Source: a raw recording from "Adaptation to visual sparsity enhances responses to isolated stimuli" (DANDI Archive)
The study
The authors image genetically targeted neurons of the motion-vision pathways in the optic lobe of living, head-fixed flies by two-photon microscopy while the fly views light and dark patterns. They ask how these neurons adapt to stimulus sparsity, that is, whether contrast changes are rare and isolated or dense.

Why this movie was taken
It is one recording of many, collected across several cell types of the ON (brightening) and OFF (darkening) pathways. Here Tm3 neurons, ON-pathway medulla cells, express the calcium sensor GCaMP6f (brighter = more calcium) in a female, 2-7 days old. Top: fluorescence, background subtracted. Bottom: change from each pixel's median in this clip (grey none, white brighter, black dimmer). One plane; first minute of 15 min; 4 raw frames averaged per frame, about 0.31 s apart at the stated 13 frames/s (the file also carries a conflicting rate of 3). Smoothed and enlarged 2x; scale not recorded. Stimuli and their times are not recorded. Speckle is photon noise; paired black and white edges may be tissue motion; faint stripes may be stray stimulus light. No structures are labelled, and the picture may be rotated or mirrored. It was not chosen for its content and may be uneventful.

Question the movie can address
Does Tm3 fluorescence change during this minute, where and when, and can any change be told apart from tissue motion, noise or stray light?

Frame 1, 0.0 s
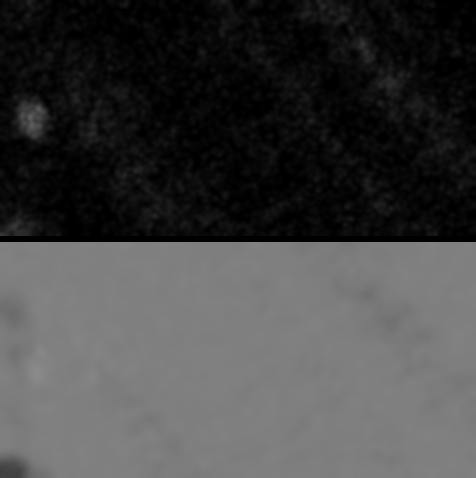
Tm3 neurons carry brightening signals through the medulla. Known anatomy puts each cell body in the medulla cortex, with arbors in several medulla layers and an axon ending in the lobula. L1 releases glutamate, which inhibits Tm3. When light rises, L1 hyperpolarizes and releases less, so Tm3 depolarizes, calcium enters and GCaMP6f brightens. Cholinergic Tm3 output then helps drive T4, the first direction-selective ON cells. The study asks whether such cells adjust their responses when contrast changes are rare rather than dense.

Here the labelled neurons rest at low fluorescence. Two faint, patchy, roughly parallel bands are probably rows of Tm3 arbors in different layers, each patch pooling processes from one or more columns. The compact bright body beside one band could be a soma or a thick neurite, and its brightness may reflect more indicator rather than more calcium.

Parts of both bands sit slightly below their clip median, and structures at the field edge nearest the bright body sit further below. Calcium there may therefore be lower now than later. However, the bright body is light on one flank with dimmer tissue beside it, which suggests a tissue offset from its usual position. One frame cannot separate displacement from calcium, so no response can be claimed yet.

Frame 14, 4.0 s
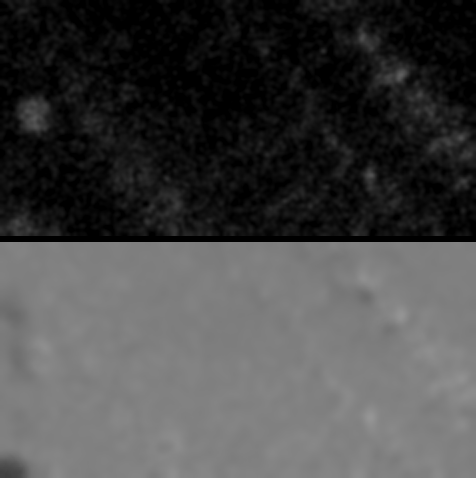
Tm3 arbors in the band farther from the bright body probably had a calcium rise that passed from column to column. Arbors at one end brightened by 0.3-0.6 s, neighbours farther along peaked around 1.5 s, and the opposite end peaked at about 2.2 s as the first arbors faded. The rises are small but exceed the band's resting scatter. By 4.0 s the central and opposite patches begin to brighten together, while the first end stays near rest. Medulla columns map neighbouring points in visual space, so a bright edge crossing the view could recruit them in this order. Separate flashes could too, and stimulus timing is unknown.

A fainter strand between the two bands, not noted earlier, also shows patches appearing farther along it over time, perhaps the same columns in another layer, though this is close to noise.

The bright body hardly changed, which argues against a field-wide brightness shift. However, the far band shows paired light and dark flanks by 4.0 s, so displacement contributes there. The sequence favours calcium without proving it.

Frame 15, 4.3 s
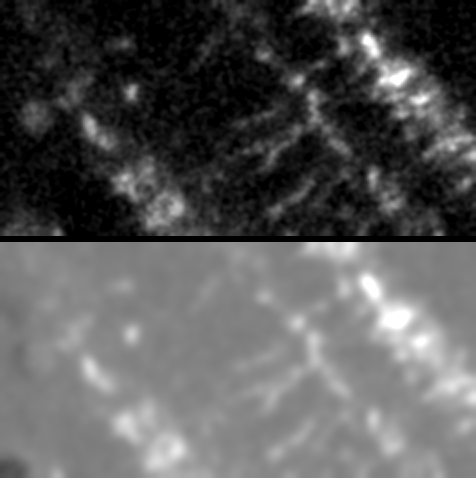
Tm3 neurons now show a strong, nearly synchronous calcium rise. Within one 0.31 s step, arbors along both main bands brighten, most strongly in the far band, and so does the strand between them. That strand is therefore a real arbor layer, as suspected. Thin processes crossing between it and the near band also light up, probably axons or neurites linking the layers within columns, so calcium appears to rise along connecting fibres as well as in the terminals.

Simultaneous recruitment of many columns suggests a widespread light increment releasing Tm3 from L1 inhibition, although the stimulus is unknown. GCaMP6f is fast enough for this onset.

Displacement would pair gains with losses, yet here almost every labelled process gains. Even stray light would not pick out arbors and fibres; dark gaps are weaker evidence, because each frame's background was subtracted. The bright body stays within its earlier range, perhaps because it is a weakly responding soma. The earlier column-to-column rises were several-fold smaller, so they reflect weaker or more local drive than this widespread increment.

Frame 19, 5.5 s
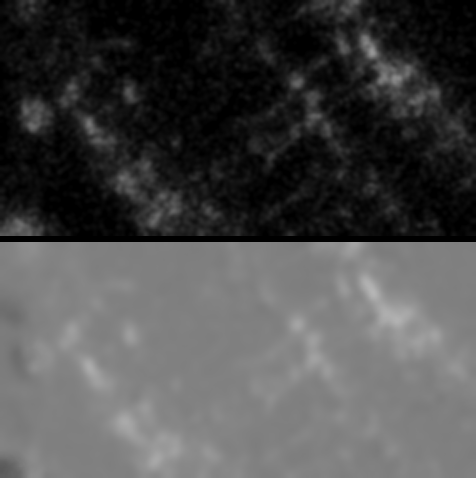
Tm3 calcium now falls back after a transient of about a second. Arbors stay near their peak through 4.6 s, begin to fade by 4.9 s, and lose most of the gain by 5.5 s, though both bands remain above their medians. A brief ON drive that wanes, followed by calcium clearance and GCaMP6f unbinding, would give this decay. It could reflect the stimulus ending or the response being transient, and without stimulus times it is no evidence of adaptation.

The decline is uneven. At one end of the far band, and in the neighbouring part of the middle strand, arbors fade first, while patches farther along stay bright to 5.2 s. Because two layers share this order, the same columns probably lost drive earlier, as a moving or local stimulus could cause.

Crossing fibres fade largely in place, favouring calcium over sideways motion. The rounded structure at the near edge rises with the arbors but peaks at 4.9 s, one step later, and falls much more slowly. A soma filling and emptying slowly would behave this way, although a focus change could add to it. The bright body shows no clear change beyond its noise.

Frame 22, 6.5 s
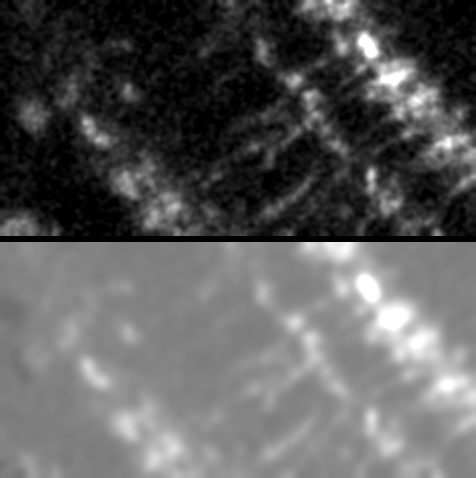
Tm3 neurons fire a second calcium transient after nearly returning to rest. At 5.8 s both bands and the middle strand sit only slightly above their medians, so the first response has largely cleared. Calcium then climbs along the far band and middle strand together at 6.2 s and steepens by 6.5 s, while the near band gains less. This intermediate level may simply mean that drive began partway through the averaged frame. The columns that faded first rejoin with the rest, so their early decline was not a lasting loss of responsiveness.

Crossing fibres brighten again in the same places, supporting a calcium rise through the whole arbor. Recurrence about 2 s after the first onset suggests repeated widespread ON drive. Tm3 cells in a second fly, also recorded from the start of its session, show both transients at the same moments, so a shared stimulus programme is much more likely than spontaneous activity.

The bright body shifts slightly but does not lose signal, and some patches shift too. Small motion therefore accompanies the response, but it cannot readily explain gains across three layers.

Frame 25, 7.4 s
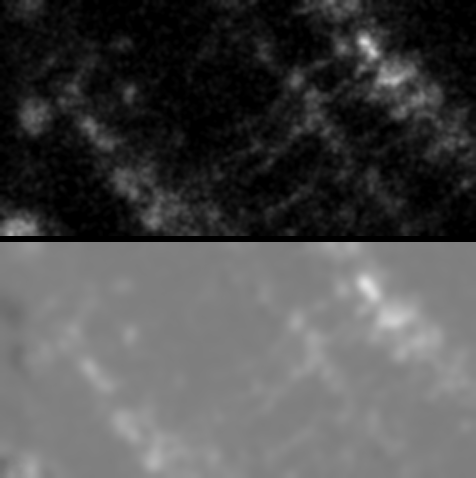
Tm3 calcium is clearing from the second transient, which again lasted about a second. Arbors hold most of their gain at 6.8 s, weaken by 7.1 s and are well down by 7.4 s, though both main bands stay above their medians. GCaMP6f's own decay takes a few hundred milliseconds, so ON drive had probably waned by about 6.8 s. A second rise and fall of similar length fits repeated stimulation, but two cycles cannot establish a rhythm or show adaptation.

Columns again differ in timing. At one end of the far band, arbors already dim at 6.8 s, and the adjoining middle-strand patches nearly vanish by 7.4 s, while arbors toward the other end stay brightest. Earlier loss of drive there is likely, since decay in two layers follows the same order.

The rounded edge structure peaks at 6.8 s, one step after most arbors, and still holds most of its signal at 7.4 s. Its second peak is higher than its first, as if slow somatic calcium were adding up, though a drifting focus would also raise it. The bright body again changes no more than its noise.

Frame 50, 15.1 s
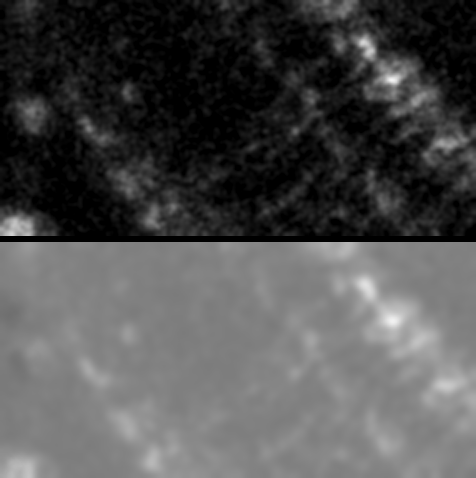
Tm3 neurons keep a regular rhythm of calcium transients, four more in this interval, peaking near 8.6, 10.6, 12.6 and 14.6 s. With the first two they form a series about 2.0 s apart, each lasting 0.8-1 s, and arbors in all three layers rise together, as periodic widespread ON drive would cause. Tm3 cells in a second fly fire the same series at the same times, which ties it to a shared stimulus. Calcium falls most of the way to rest between peaks.

The layers do not hold their strength equally. From the first transient to the sixth, near-band peaks shrink by about half, while far-band peaks lose only about 14%. Adaptation might contribute, but within the middle strand the patches near the crossing fibres weaken while those at one end do not, and the rounded edge structure grows with every cycle. A tilt or slow focus drift would explain that uneven pattern more simply.

The rounded edge structure and bright body remain visible while the arbors go dark, so lost focus or illumination cannot explain the troughs. The edge structure repeatedly peaks one step late and keeps most of its signal through each trough, as slow somatic calcium would.

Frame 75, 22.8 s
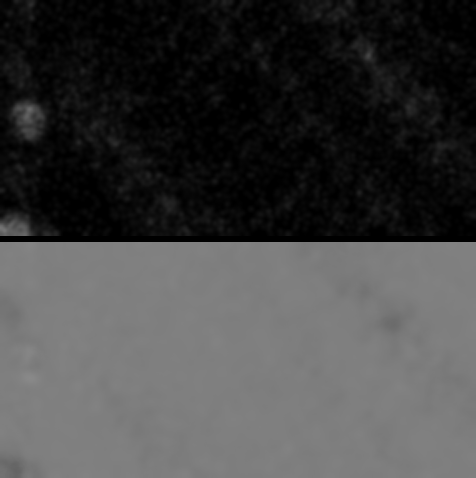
Tm3 neurons complete one last transient and then settle into sustained low calcium. Arbors in all three layers and the crossing fibres, already rising at 16.3 s, peak together at about 16.6 s, two seconds after the previous peak. They are much weaker at 17.5 s, nearly dark by 18.5 s, and stay flat to 22.8 s. Two further cycles would have fallen in this time, so the repeated drive has stopped. A second fly's Tm3 cells fall silent at the same moment, so the stimulus programme probably changed.

Loss of periodic light increments would leave L1 inhibition unrelieved and explain the quiet. Adaptation could also silence the cells, but so abrupt and shared a stop after a far-band response of nearly full size makes that less likely.

The bright body keeps a rounded outline, as a soma would, so gross focus loss is unlikely. The rounded edge structure loses about two thirds of its signal between 16.9 and 20 s, with a time constant near 1.5 s against 0.6 s for the arbors, as expected if calcium leaves a soma slowly. Far-band patches now sit just below their medians, so the clip median slightly overstates their true rest.

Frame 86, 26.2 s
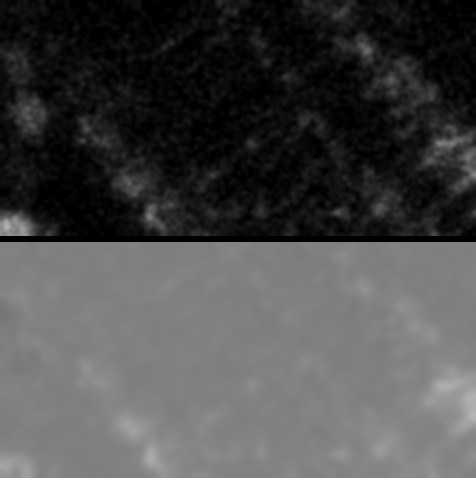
Tm3 neurons respond again after roughly five seconds of quiet, first in a few columns and then widely. At 24.0 s calcium rises sharply in a cluster at one end of the far band and in the neighbouring middle-strand arbors, while the opposite end gains only slightly. The first cluster has largely faded by 24.9 s as the opposite end strengthens. By 25.5 s all three layers and a crossing fibre are brighter, and at 26.2 s that opposite end and several near-band columns remain high.

Local recruitment across layers suggests an ON stimulus covering a few columns, then a broader or moving one. The order recalls the opening seconds, making the moving-edge reading more plausible again, though overlapping onsets prevent proof. Renewed responses argue that lasting adaptation did not cause the silence.

The rounded edge structure roughly doubles along with the arbors, as it also rose with them in the earlier transients. The bright body meanwhile dims slightly and softens at 26.2 s, so displacement probably contributes near them, but it cannot easily explain gains across separate layers.

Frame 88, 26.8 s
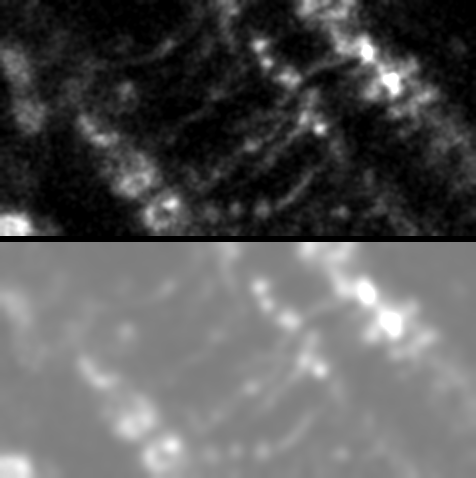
Tm3 neurons launch another strong calcium transient while the columns active just before are shutting down. By 26.5 s, arbors toward the far-band end that led at 24.0 s, the bead-like middle-strand swellings, crossing fibres and near-band patches have all brightened; by 26.8 s two far-band patches climb further. Meanwhile, the opposite far-band end, the brightest part of that band at 26.2 s, fades. Drive has probably moved to a different set of columns, as a second ON edge or patterned stimulus could cause, about 2.5 s after the last local onset at that end.

Beads in the middle strand are probably synaptic varicosities. One near-band arbor shows a bright rim around a dark core, perhaps Tm3 branches wrapping unlabelled neurites.

Another rounded profile beside the bright body, almost invisible through all the earlier transients, more than triples between 26.2 and 26.8 s, and the bright body gains by about half. They may be somata of columns now driven, but newly sharp fibres and beads suggest that the imaged plane has also shifted in depth. Such a shift cannot readily explain gains this large across three layers.

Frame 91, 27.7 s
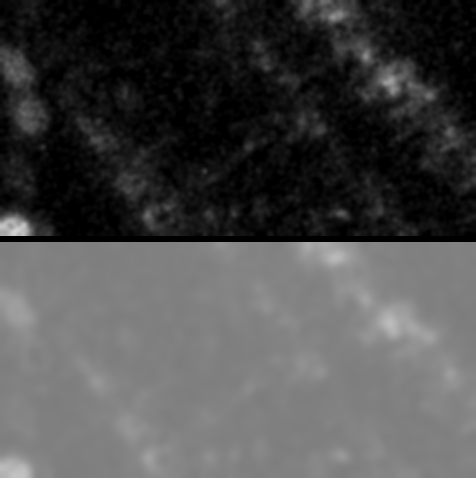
Tm3 neurons are clearing calcium from this transient, but not before columns at the lagging far-band end get their turn. At 27.1 s those arbors, and patches in the neighbouring part of the middle strand, brighten while the near band, crossing fibres and leading middle-strand beads already fade. The delay is shared by two layers and the order repeats that at 24.0-24.9 s, so an ON stimulus reaching these columns successively remains plausible. The lagging columns' fade at 26.8 s was therefore a brief dip between responses rather than a lasting shutdown.

By 27.4 s all layers are falling, and at 27.7 s the near band and middle strand retain about a quarter of their peak gain and the far band more than a third, all still well above their medians. The far band keeps the most signal, probably because its last columns peaked latest, although slower clearance in larger terminals is possible.

The bright body dims modestly, while two rounded profiles at the near edge, perhaps somata, persist as arbors darken. Gross focus loss is thus unlikely, though small shifts remain possible.

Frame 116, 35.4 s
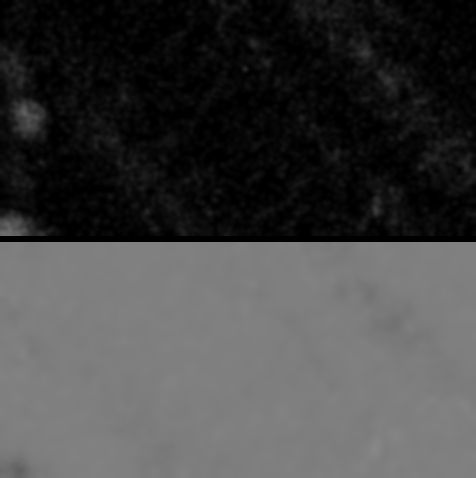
Tm3 neurons return to a second long quiet state. By 28.9 s arbors in all three layers and the crossing fibres have lost nearly all their calcium signal, and most stay low to 35.4 s. One exception is a small patch near the leading far-band end, which flares alone to more than twice its rest level at 28.9-29.2 s and is gone by 29.8 s, probably a few columns receiving brief local drive. No regular 2 s cycle appears, so strong periodic ON drive is absent. Far-band patches fall below their medians as in the first silence, which suggests a repeatable resting level.

The outermost rounded profile at the near edge dims more slowly, remaining slightly bright at 28.9 and 30.2 s after the arbors have emptied. Slower calcium clearance in a soma would explain this, but drift could too. The neighbouring body stays rounded and visible, so the silence is not a gross loss of focus.

At 35.4 s a small middle-strand patch is brighter, about five times beyond its resting scatter, perhaps the start of local drive; the adjacent lagging far-band end barely changes.

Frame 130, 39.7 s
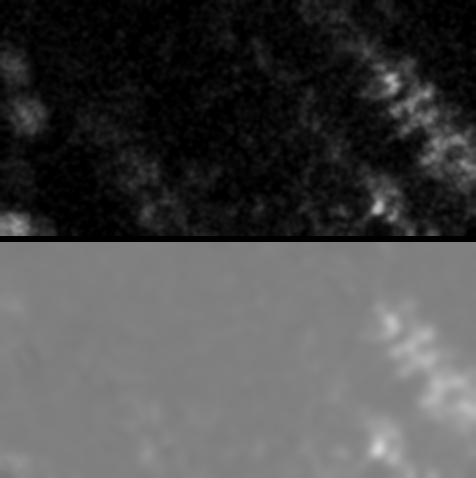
Tm3 neurons leave their second silence, weakly at first and then with a strong calcium rise confined to part of the column array. The middle-strand patch at 35.4 s has faded by 36.0 s; it stood clear of the resting scatter, so it was probably a brief local response or small displacement of one arbor rather than sustained drive. Far-band arbors toward the leading end and centre brighten from 36.9 s and peak around 37.8 s, and the lagging end follows with a peak at 38.5 s. All weaken by 39.1 s. This weak sequence could be a faint or small ON stimulus crossing the columns.

By 39.7 s calcium has climbed steeply from the middle of the far band to its lagging end, and in the adjoining middle-strand arbors. The extreme leading end stays near its median, and the near band gains only faintly. Shared recruitment in two layers suggests that a local ON stimulus, or an edge partway across the view, is driving neighbouring columns; uneven sampling of columns by the plane could sharpen the boundary.

The bright body barely changes, and the gain is confined to some columns, so motion or even stray light cannot readily explain this rise.

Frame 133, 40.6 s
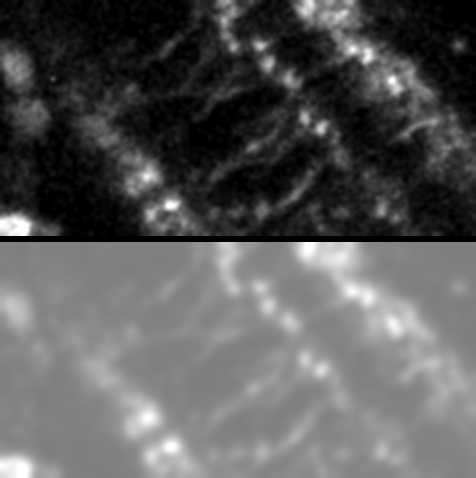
Tm3 calcium sweeps along the column array toward the end that led at 24.0 s, reversing the earlier order. Lagging-end arbors of the far band and their middle-strand neighbours climb to a peak at 40.0 s, while the leading end only begins to brighten. It is strong by 40.3 s and stronger by 40.6 s, when the lagging columns have lost much of their signal. The middle strand follows the same order, ending with its beads, and the near band fills from one patch along its length as crossing fibres light up.

A fixed delay between columns would not reverse, so the order probably follows the stimulus, such as an ON edge travelling the opposite way. Successive local increments could also do this.

At 40.6 s, however, the bright body brightens sharply and several fibres sharpen together. Somatic calcium may contribute, but a focus shift could exaggerate this last step; the sequence through 40.3 s is the safer evidence.

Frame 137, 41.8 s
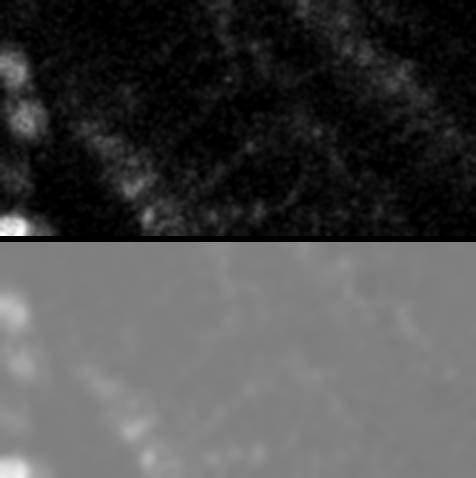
Tm3 neurons finish this sweep and clear their calcium almost completely within about a second. The near band peaks last: at 40.9 s more of its arbors fill while the far band and middle strand already weaken, and crossing fibres stay lit. All three layers then fall steeply by 41.2 s and more slowly to near rest at 41.8 s, as expected if drive ended around 40.9 s, followed by calcium clearance and GCaMP6f unbinding.

The near band now keeps the most arbor signal, whereas the far band did at 27.7 s. This weakens my suggestion of slower clearance in far-band terminals; recent peak timing is a simpler explanation.

The two rounded edge profiles brighten by 40.9 s and stay bright as arbors empty. Slow somatic calcium would fit, and if they are somata, the near band is probably the distal medulla layer. However, their outlines sharpen and near-band patches shift slightly, so refocusing or displacement probably contributes.

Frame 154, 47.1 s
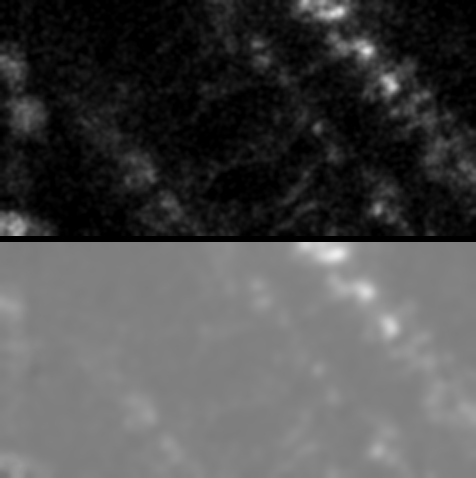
Tm3 neurons fall silent a third time, then begin another broad calcium rise. Arbors in the far band and middle strand reach rest by 42.8 s, the near band shortly after, and they stay low to 46.2 s, with the far band again just below its median. This repeatable floor suggests ON drive is absent between bursts, though brief local responses occur.

The two rounded edge profiles empty more slowly. The outermost fades gradually to about 45 s while its neighbour keeps a crisp outline, which favours slow somatic calcium clearance over refocusing alone.

A small arbor at one far-band end lights faintly at 45.2 and 46.2 s, perhaps weak local drive or slight displacement. The burst itself starts at the opposite end, on the side of the rounded profiles: the outermost arbors there rise alone at 46.5 s, neighbours join at 46.8 s, and by 47.1 s calcium is strong along that half while the other end lags. Discrete middle-strand patches and crossing fibres join, with a weaker gain in the near band. Drive therefore seems to enter the columns from that end. The rounded bodies rise only modestly at 47.1 s, so uniform stray light is unlikely.

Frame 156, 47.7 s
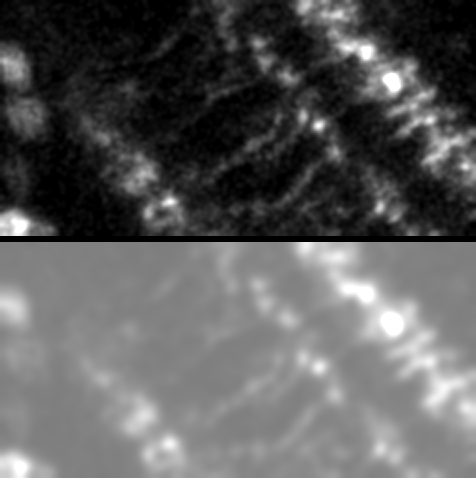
Tm3 neurons carry this fourth burst from a partial response to one involving nearly the whole imaged array. By 47.4 s, far-band arbors at the end away from the rounded profiles, which lagged at 47.1 s, climb steeply and resolve into parallel branches. They strengthen further by 47.7 s, when the first-active arbors at the other extreme have levelled off or slightly dimmed. ON drive has therefore probably spread along the columns, but apart from that early extreme they reach half-height within about 0.2 s of one another, so this is not the clear sweep seen at 40 s.

Middle-strand beads, near-band arbors and crossing fibres rise over the same two steps, consistent with calcium entry throughout each neuron. The ring-like near-band arbor seen at 26.5 s reappears, so its dark core is probably a lasting unlabelled space.

The rounded bodies now brighten too, but unequally: from 46.8 to 47.7 s the outermost profile and the large edge structure rise nearly threefold, whereas the bright body gains less than twofold. Unequal gains argue against uniform stray light and could reflect somatic calcium, but a small focus shift may contribute, as the fibres also sharpen.

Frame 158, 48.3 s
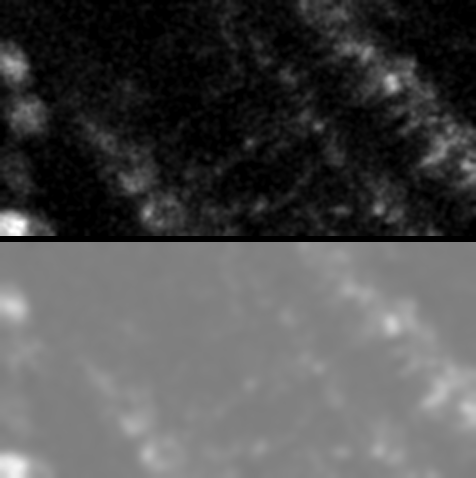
Tm3 neurons are now clearing the fourth burst, and their arbors lose calcium quickly in all three layers. The far band and middle-strand beads dim sharply by 48.0 s and further by 48.3 s, while the crossing fibres shrink to faint traces with a few brighter points. A fall this fast fits ON drive ending near 47.7 s, followed by calcium removal and GCaMP6f unbinding.

Clearance roughly follows recruitment. Far-band arbors toward the end that was active first at 47.1 s fade most, whereas those at the late-recruited end, and the neighbouring middle-strand beads, hold more signal and change little after 48.0 s. This shared order across two layers strengthens the idea that drive reached the columns successively, although unequal peak heights also contribute.

The bright body and outermost rounded profile stay bright while the arbors empty. Gross focus loss or dimmer illumination therefore cannot explain the fall. Slower calcium clearance in somata is likely, though blurring of the fibres leaves room for a small focus shift.

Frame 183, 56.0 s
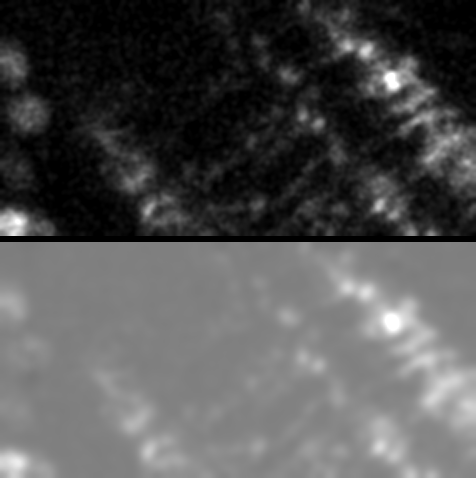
Tm3 neurons complete the fourth burst, rest for about three seconds, then build into a fifth response. By 49.5 s arbors in all three layers are nearly empty, and they stay low to 52.3 s, with the far band again just below its median. The outermost rounded profile dims more slowly, repeating the slow somatic clearance suggested earlier.

The build-up has two stages. From 53.2 to 54.5 s calcium rises weakly, strongest in the centre of the far band and then its half toward the rounded profiles, with some middle-strand arbors. From 54.8 s the centre and the end away from the rounded profiles take over, and that end surges by 55.4 s and peaks at 55.7 s. These columns were recruited late at 47.4 s, so their lead in the strong stage suggests that order follows the stimulus rather than a fixed delay. By 56.0 s activity is strong along most of the far band, in middle-strand beads, crossing fibres and the near band, which lagged.

The weak stage may be a separate small or faint stimulus preceding a stronger edge. By 56.0 s the bright body gains about 40%, while the outermost profile and edge structure roughly double, so somatic calcium or refocusing contributes, but uniform stray light does not.

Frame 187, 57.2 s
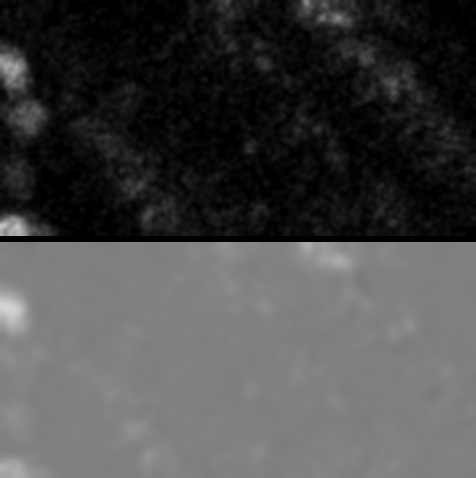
Tm3 calcium finishes the fifth burst by passing along the column array, then clears within about a second. Far-band arbors at the end away from the rounded profiles are already fading at 56.3 s, while the bright central patch persists. By 56.6 s the opposite extreme has risen, along with the middle-strand arbors and a thin fibre nearby, as middle-strand arbors at the first end empty. Two layers share this order, which reverses the recruitment at 47.1-47.7 s. An ON edge moving the other way would fit, though successive local increments remain possible.

The near band holds its signal to 56.6 s. By 57.2 s most arbors are close to their medians, and the last-recruited far-band end keeps the clearest gain.

The outermost rounded profile, already raised at 56.0 s, doubles again to a peak at 56.6 s, the same step as the far-band end nearest it, and keeps about two thirds of that gain at 57.2 s as arbors empty. Its calcium therefore seems to rise on time with its own columns and to clear slowly, although slight displacement may contribute; dimmer illumination cannot explain the arbors' fall.

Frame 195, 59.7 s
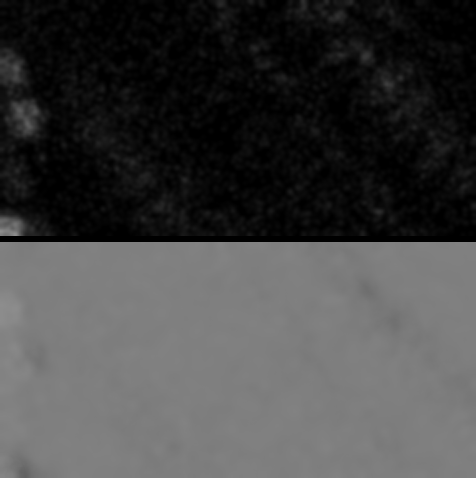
Tm3 neurons return to rest a fifth time, and calcium leaves their arbors well before it leaves the probable somata. The last-recruited far-band end keeps only a trace of signal at 57.5 s and is nearly empty by 58.2 s. The arbors then stay low to 59.7 s, apart from one faint central far-band patch that flickers at 59.1 s, and far-band patches sit just below their medians, the same floor as in earlier silences. Strong ON drive is therefore probably absent again.

The outermost rounded profile is still bright at 58.5 s and nears its earlier level only by about 59.4 s. It declines steadily, losing most of its gain before 58.5 s, with a time constant near 1.5 s against about 0.6 s in the arbors. A soma's small surface-to-volume ratio would slow calcium removal in this way. Dark flanks beside its neighbour and the bright body late in the interval show that slight displacement also contributes.

Over the minute, repeated gains across separate layers with changing column order support real Tm3 calcium responses. Their times match those of Tm3 cells in a second fly, which points to visual drive, but without stimulus times adaptation cannot be judged.

